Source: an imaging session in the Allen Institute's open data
# Layer 1 interneurons fade during a repeated film and rebound at new footage

A mouse watched the same 81-second film twenty times in a row. Through most of the upper visual cortex, its inhibitory neurons were about as active on late showings as on the first. The cells nearest the surface, in layer 1, behaved differently. They lost roughly a tenth of their signal within four showings and stayed low. When different footage finally appeared, they came back within a second or two, and a few nearly doubled. Of 51 layer 1 cells, 32 rebounded clearly. Of 263 inhibitory cells lying 150 to 260 µm beneath them, one did.

In this mouse, then, a thin sheet of interneurons was sensitive to repetition. It lay on top of a much larger inhibitory population that mainly followed the film and the animal's running. This is one session with one switch back to new footage, so it shows what the circuit can do and leaves open how often it does so.

## The circuit and the experiment

The excitatory pyramidal cells of the cortex send their topmost dendrites into layer 1, where axons from other cortical areas and the thalamus deliver information about context. The few neurons that live in this layer are inhibitory. Many express the marker NDNF and produce long-lasting inhibition of those dendrites (Abs et al., 2018, in auditory cortex). Below, in layers 2 and 3, three other families dominate. Parvalbumin cells inhibit pyramidal cell bodies, somatostatin cells inhibit dendrites, and VIP cells mostly inhibit other interneurons.

Here an adult male mouse carried the calcium indicator jGCaMP8s in inhibitory neurons of all families, with nothing to tell them apart. A two-photon microscope followed eight planes of primary visual cortex, each 400 µm wide, about eleven times a second. This account covers 517 cell bodies, leaving out those at the image edges and likely duplicates between planes. I call the 51 cells at 44 µm depth layer 1, the 203 cells at 82–154 µm middle, and the 263 cells at 194–304 µm deep. The 82 µm plane probably lies near the lower edge of layer 1. Even the deep cells lie only in the lower part of layer 2/3 or near its border with layer 4.

The head-fixed mouse had no task and was free to run on a disc, which it did 61% of the time. It saw 26 minutes of film clips shown once each, then 27 minutes of the looping film, then 24 minutes of further single clips. "New" below means new within this session. The logged picture times ran two seconds ahead of the cells' responses and were shifted to match.

Activity means a cell's fluorescence after subtracting the glow of the surrounding fibres. Percentages refer to the whole signal, including resting brightness, and are not firing rates. They describe the median cell unless stated otherwise.

## 1. New footage reawakens layer 1

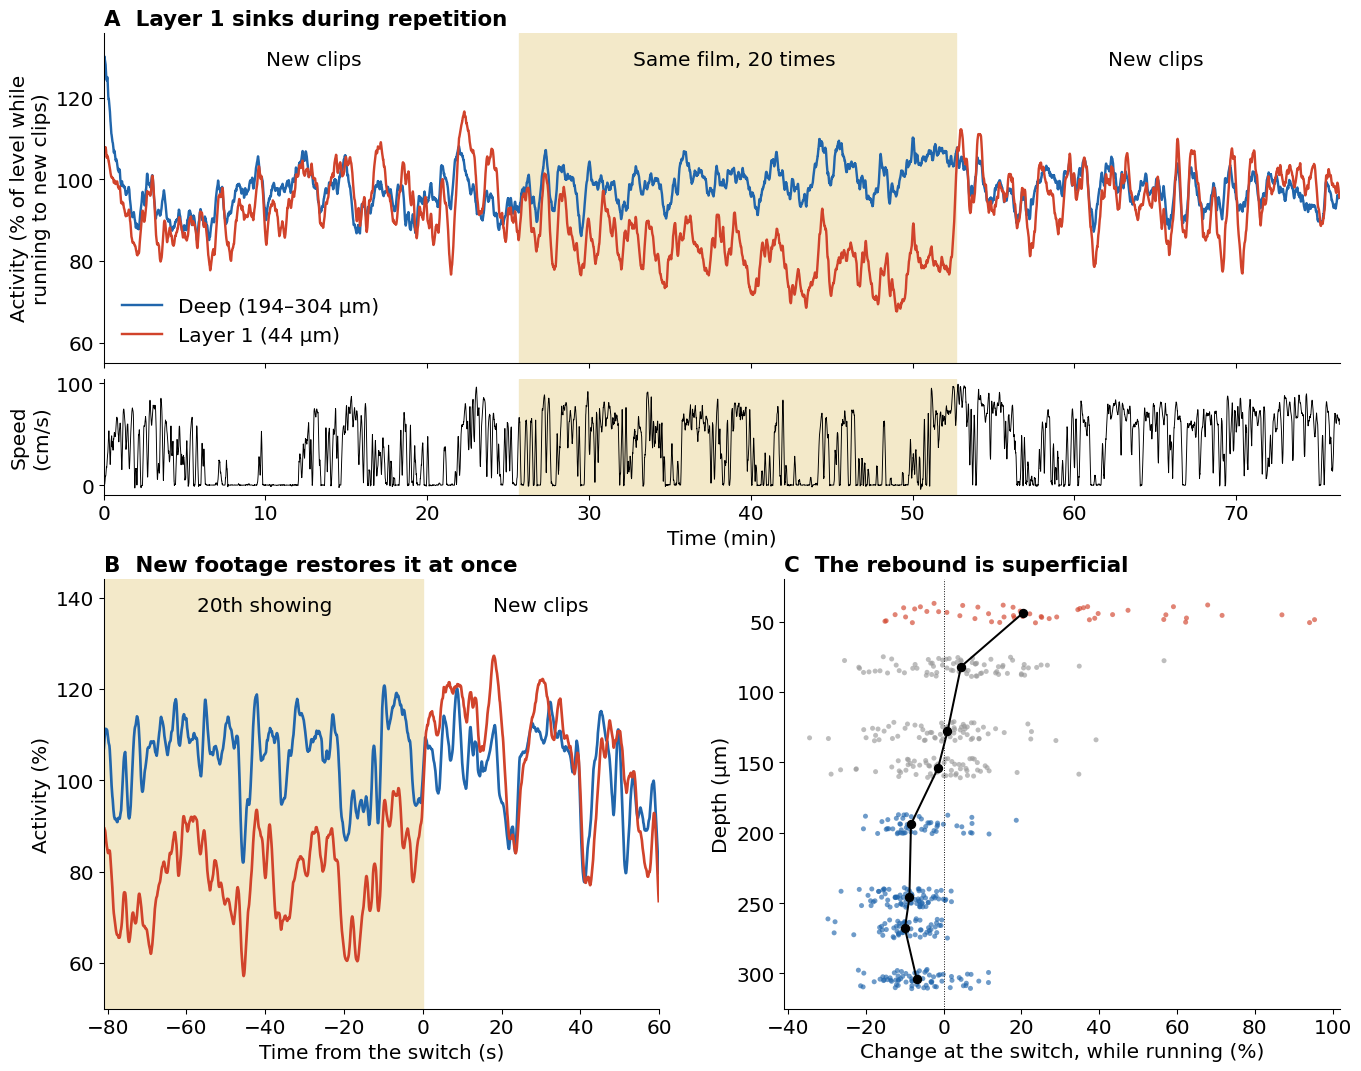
Layer 1 and the deep cells kept pace with each other during the opening clips, separated during the loop, and rejoined abruptly when it ended (panels A and B, with slow drift removed by holding new clips at 100%). Comparing running periods in the four minutes on either side of that switch, layer 1 cells rose by 20%. The three strongest rose by 87–95%.

The effect thinned out quickly with depth (panel C). Call a cell that rose by more than 15% a rebound cell. Such cells made up 63% of the population at 44 µm, 21% at 82 µm, 9% at 128 µm and 3% at 154 µm. None was found at 246 µm or below.

Layer 1 passed its usual level for new clips within a second. Most restarts of the loop briefly lifted it that far too, but those rises collapsed, and by two seconds the real switch stood above them all. No comparable fade followed in the remaining 24 minutes. The cells were therefore tracking a lasting condition, which a startle at the moment of change would not explain.

The mouse happened to be running hard through the whole last showing, so the rebound was not the start of a run. With speed restricted to 60–85 cm/s on both sides, it was still 22%. The surrounding fibres brightened by only 4%, and the cells rose by 14% even with no background subtraction. At 57 other boundaries between clips or showings, layer 1 never gained more than 7% relative to the deep cells. At this one it gained 31%.

Such fast recovery argues against exhausted cells or a bleached indicator. More probably the cells remained fully able to respond, and the input evoked by that particular film had weakened or was being cancelled.

## 2. The same cells began fading within a few showings

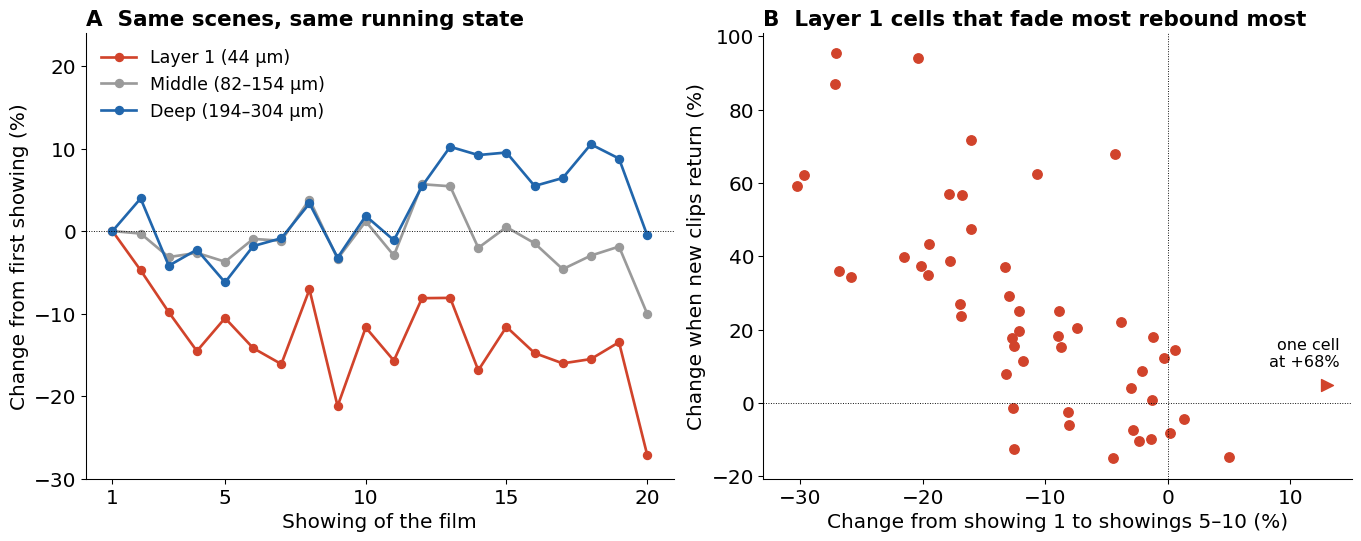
A rebound alone could mean that the looping film was simply a poor stimulus for layer 1. Its first showing argues otherwise: during running, that showing drove layer 1 cells to 95–100% of their level for new clips. Most of the loss came with repetition. For the same scenes in the same running state, layer 1 was down 5% on the second showing, 10% on the third and 15% on the fourth (panel A). Across showings five to ten it was down 12%, while middle and deep cells were unchanged to within about 1%.

The mouse also ran more over those first showings, and the boost from running wanes as running continues (finding 3). Allowing for this, layer 1 was down 8–10% by the fourth showing and went on sinking, to 13–21% down in the last five.

Once drift was removed, fading and rebound picked out the same cells (panel B; rank correlation −0.75). All 32 layer 1 rebound cells had faded, by a median of 16%. The other 19 had lost much less (2–8%, depending on the allowance for drift).

The main rival is focus. The layer 1 plane drifted about 9 µm in depth, and 47 of its 51 cells brightened or dimmed by more than a factor of 1.5. That makes the size of the fade uncertain, although it remained 12% when the measured focus was allowed for. Drift cannot explain the rebound, because the focus held still for five minutes on either side of the switch. Cells that were gradually brightening rebounded by 15%, and cells that were dimming rebounded by 23%.

The fade did not require running. From the fifth showing onward, layer 1 sat 18% below its new-clip level when the mouse ran and 19% below when it stood still. Nor did the cells stop following the film. Their pattern of peaks and troughs in the last five showings matched that in the first five (correlation 0.77), about as well as it did in deep cells (0.78).

Each scene returned only once every 81 seconds. If the fade is specific to scenes, whatever stored them lasted more than a minute and survived other visual input. Slowly recovering synapses could do this, as could feedback from an area that recognises the film. Other work offers a precedent over days: NDNF cells in auditory cortex respond less to sounds repeated without learned significance, and more to sounds that predict a shock (Abs et al., 2018). This session suggests that a similar decline can begin in visual cortex within about five minutes.

## 3. Deep cells follow recent running and barely register the switch

Deep cells were 8% lower in the four minutes after the switch than in the four before. It is tempting to see a seesaw. Somatostatin cells in visual cortex become more active as a stimulus grows familiar over days (Hayden et al., 2021), and in auditory cortex they strongly restrain the sensory responses of NDNF cells (Abs et al., 2018). Growing inhibition from below could thus be what quiets layer 1.

But the deep cells fell before the footage changed. They were up 5–11% in showings twelve to nineteen, when the mouse rested more, and back at their starting level in the twentieth, when it ran throughout. From that showing to the next 81 seconds they lost only 2%, while middle cells gained 7% and layer 1 gained 34%.

The likely cause is that the effect of running wanes, perhaps as arousal settles. Even during new clips, cells in all three groups were 6–8% more active in runs that followed a restful minute than after a minute of almost continuous running. With this allowed for, deep cells sat only a few percent above their first showing through most of the loop, and their drop at the switch all but vanished. Layer 1 thus recovered without the deep population letting go, although a small somatostatin subgroup could be hidden in the average.

## 4. The rebound cells form a group that fluctuates together

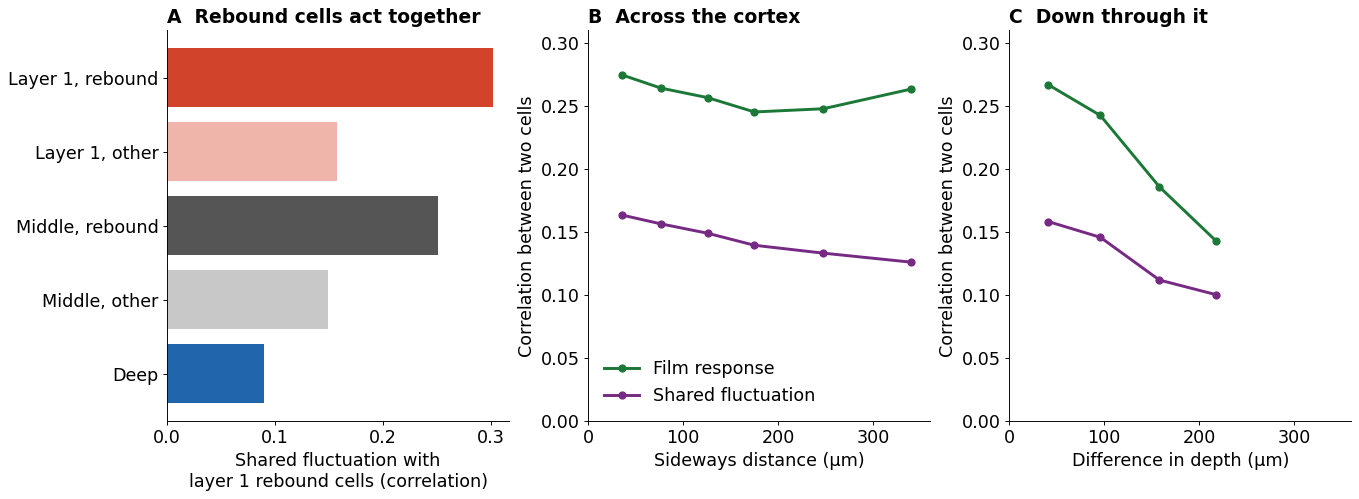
After the average effects of film and running are removed, a cell's activity still varies from moment to moment. Interneurons shared some of this variation, with a mean correlation of 0.12 between pairs. One population-wide fluctuation accounted for 14% of it and moved 98% of cells in the same direction.

The layer 1 rebound cells were bound much more tightly (panel A). They correlated with one another at 0.30, against 0.16 with other cells in the same plane and 0.09 with deep cells. None of 2,000 random sets of layer 1 cells was as coherent. They also favoured the 24 rebound cells of the middle planes (0.25) over the other cells there (0.15), although those rebound cells were brighter and so easier to measure. The grouping persisted in the last ten showings, after the steepest fading, and it survived without background subtraction.

These cells did not form a patch. They were scattered across layer 1 like a random sample, and pairs more than 250 µm apart still correlated at 0.25. This looks like a cell type, or a set of cells contacted by the same widely branching axons.

My guess is that most are NDNF cells, such as neurogliaform cells, because their abundance falls so steeply below the surface. Superficial VIP cells are the other candidate, since they are driven by novel images and suppressed by familiar ones (Garrett et al., 2020). The distinction matters. NDNF cells would add inhibition to pyramidal dendrites during new scenes, whereas VIP cells would tend to remove it.

## 5. Depth separates interneurons more than sideways distance does

Two cells in nearby planes had about equally similar film responses whether they were 35 µm or 340 µm apart sideways (correlations of 0.27 and 0.26; panel B above). Depth mattered far more. Among cells lying nearly above one another, similarity fell from 0.27 at a depth difference of about 40 µm to 0.14 at about 220 µm (panel C).

Shared fluctuations did have a modest local component, falling from 0.16 to 0.13 across the field, which was more than shuffled cell positions produced. They fell further, from 0.16 to 0.10, over the shorter vertical distance. These comparisons use cells in different planes, which limits the spill of light between neighbours.

On this scale, interneuron activity changes gradually with depth and little sideways. The likely reason is that cell families and incoming axons are both sorted by depth, whereas 400 µm of cortex covers a limited part of the visual field, which broadly tuned interneurons sample in overlapping ways. Molecular identification in other experiments has shown that interneurons of the same type are especially strongly correlated (Bugeon et al., 2022).

## 6. Nearly every interneuron follows the film

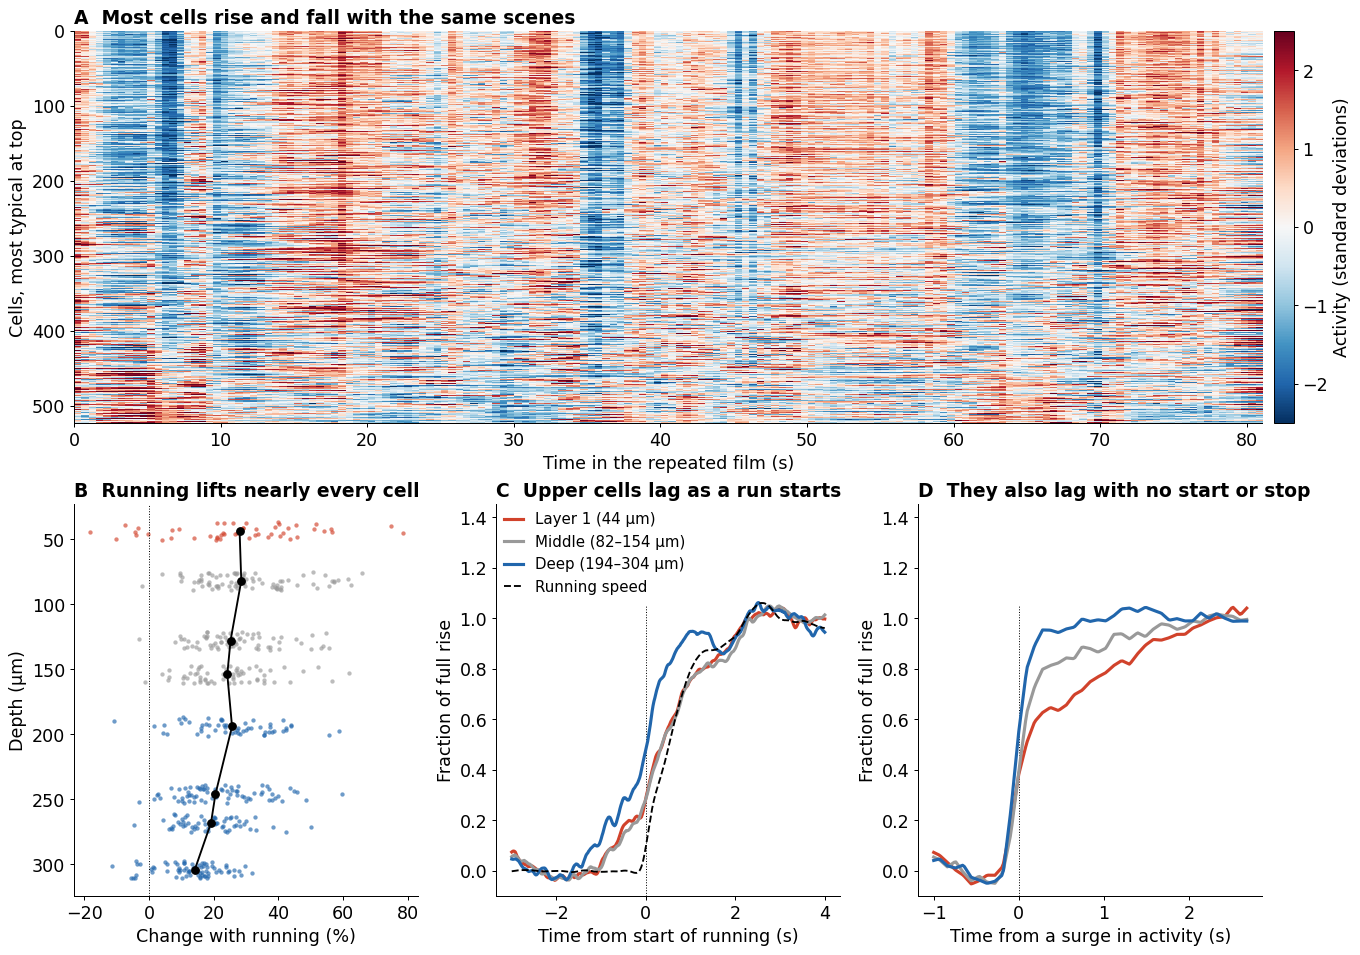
The film reliably drove 493 of the 517 cells (95%), judged against responses shifted randomly in time. A typical cell's average over odd showings matched its average over even showings with a correlation of 0.80, rising to 0.88 once running was accounted for. On a showing left out of the estimate, the film predicted 30% of a cell's variance. Adding running raised this to 57%.

Much of the response was common to the population (panel A). A single time course carried 32% of the film-locked variance, with shared troughs near 6, 36 and 65 seconds. This fits interneurons pooling input from many nearby excitatory cells, so that inhibition scales with the overall drive a scene provides.

The population nevertheless distinguished scenes well. Simple pattern matching identified the correct second of the film, out of 81, in 83% of cases. Fifty cells achieved 63–67% whether they came from layer 1, the middle or the deep planes. Layer 1 thus carries about as much scene detail as the cells beneath it.

Eighteen cells ran against the majority, as VIP cells that prefer low contrast might (Millman et al., 2020). The evidence for a true opposing group is weak, however. The opposition disappeared without background subtraction, and these cells were simply uncorrelated with the majority during new clips.

## 7. Running lifts almost all cells, the upper ones most

For the same scenes, running raised activity in 479 cells (93%) and lowered it in 14 (3%). The typical increase was 22%, declining from 28% in layer 1 to 14% in the deepest plane (panel B above). Running also enlarged the film-driven swings 1.3- to 1.5-fold while largely preserving their shape. Pattern matching identified the second of film 93% of the time during running and 67% at rest. Most of the information survived at rest, however: a readout that discounted shared fluctuations scored 99% and 93%.

Within layer 1, a cell's running boost said almost nothing about its rebound (rank correlation −0.09). If new footage merely supplied more of the arousal that accompanies running, the two should have gone together, and deep cells should have rebounded too.

At starts from rest, all three groups began rising before the disc moved. Deep cells were halfway up as it started, and middle and layer 1 cells 0.3–0.4 s later (panel C). This need not be an order of recruitment, because the upper cells were slower in general. In surges of activity with no start or stop, the groups set off together, but after half a second deep cells had completed 95% of their rise, middle cells 83% and layer 1 only 65% (panel D). That sluggishness predicted half or more of the lag at running onset. It could reflect slowly building firing or slower calcium handling in the upper cell bodies.

Movement of the brain probably contributes to these numbers. Cells drifting out of focus gained 27% with running and cells drifting into focus gained 17%, as expected if running shifts the tissue slightly. The few suppressed cells and the layer 1 lag are doubtful for that reason. Blood flow also alters fluorescence, by about 1% on average at running onset in this area, though unevenly across cells and depths (Yogesh et al., 2025).

Broad recruitment agrees with earlier findings that VIP, somatostatin and parvalbumin cells all increase their activity with running during visual stimulation (Pakan et al., 2016). Cholinergic axons, which signal the running state to visual cortex (Yogesh and Keller, 2024), are one probable source.

## What this suggests about the circuit

Three influences met in these interneurons. The scene set the moment-to-moment pattern at every depth. Running raised and amplified that pattern almost everywhere. Recent repetition turned down one coherent group, concentrated in layer 1, where contextual input reaches pyramidal dendrites.

If those cells inhibit the dendrites, a familiar scene would leave pyramidal cells more open to feedback, and an unfamiliar one would restrict that feedback until the scene had been seen a few times. That remains a hypothesis, because no pyramidal cells were recorded. No pupil record was available either, so a form of attention distinct from running could underlie the effect. A single looping film also cannot separate memory for particular scenes from slow adaptation to their visual features. What the session does show is that the most superficial interneurons had changed after three or four viewings, and that different footage restored them within two seconds.

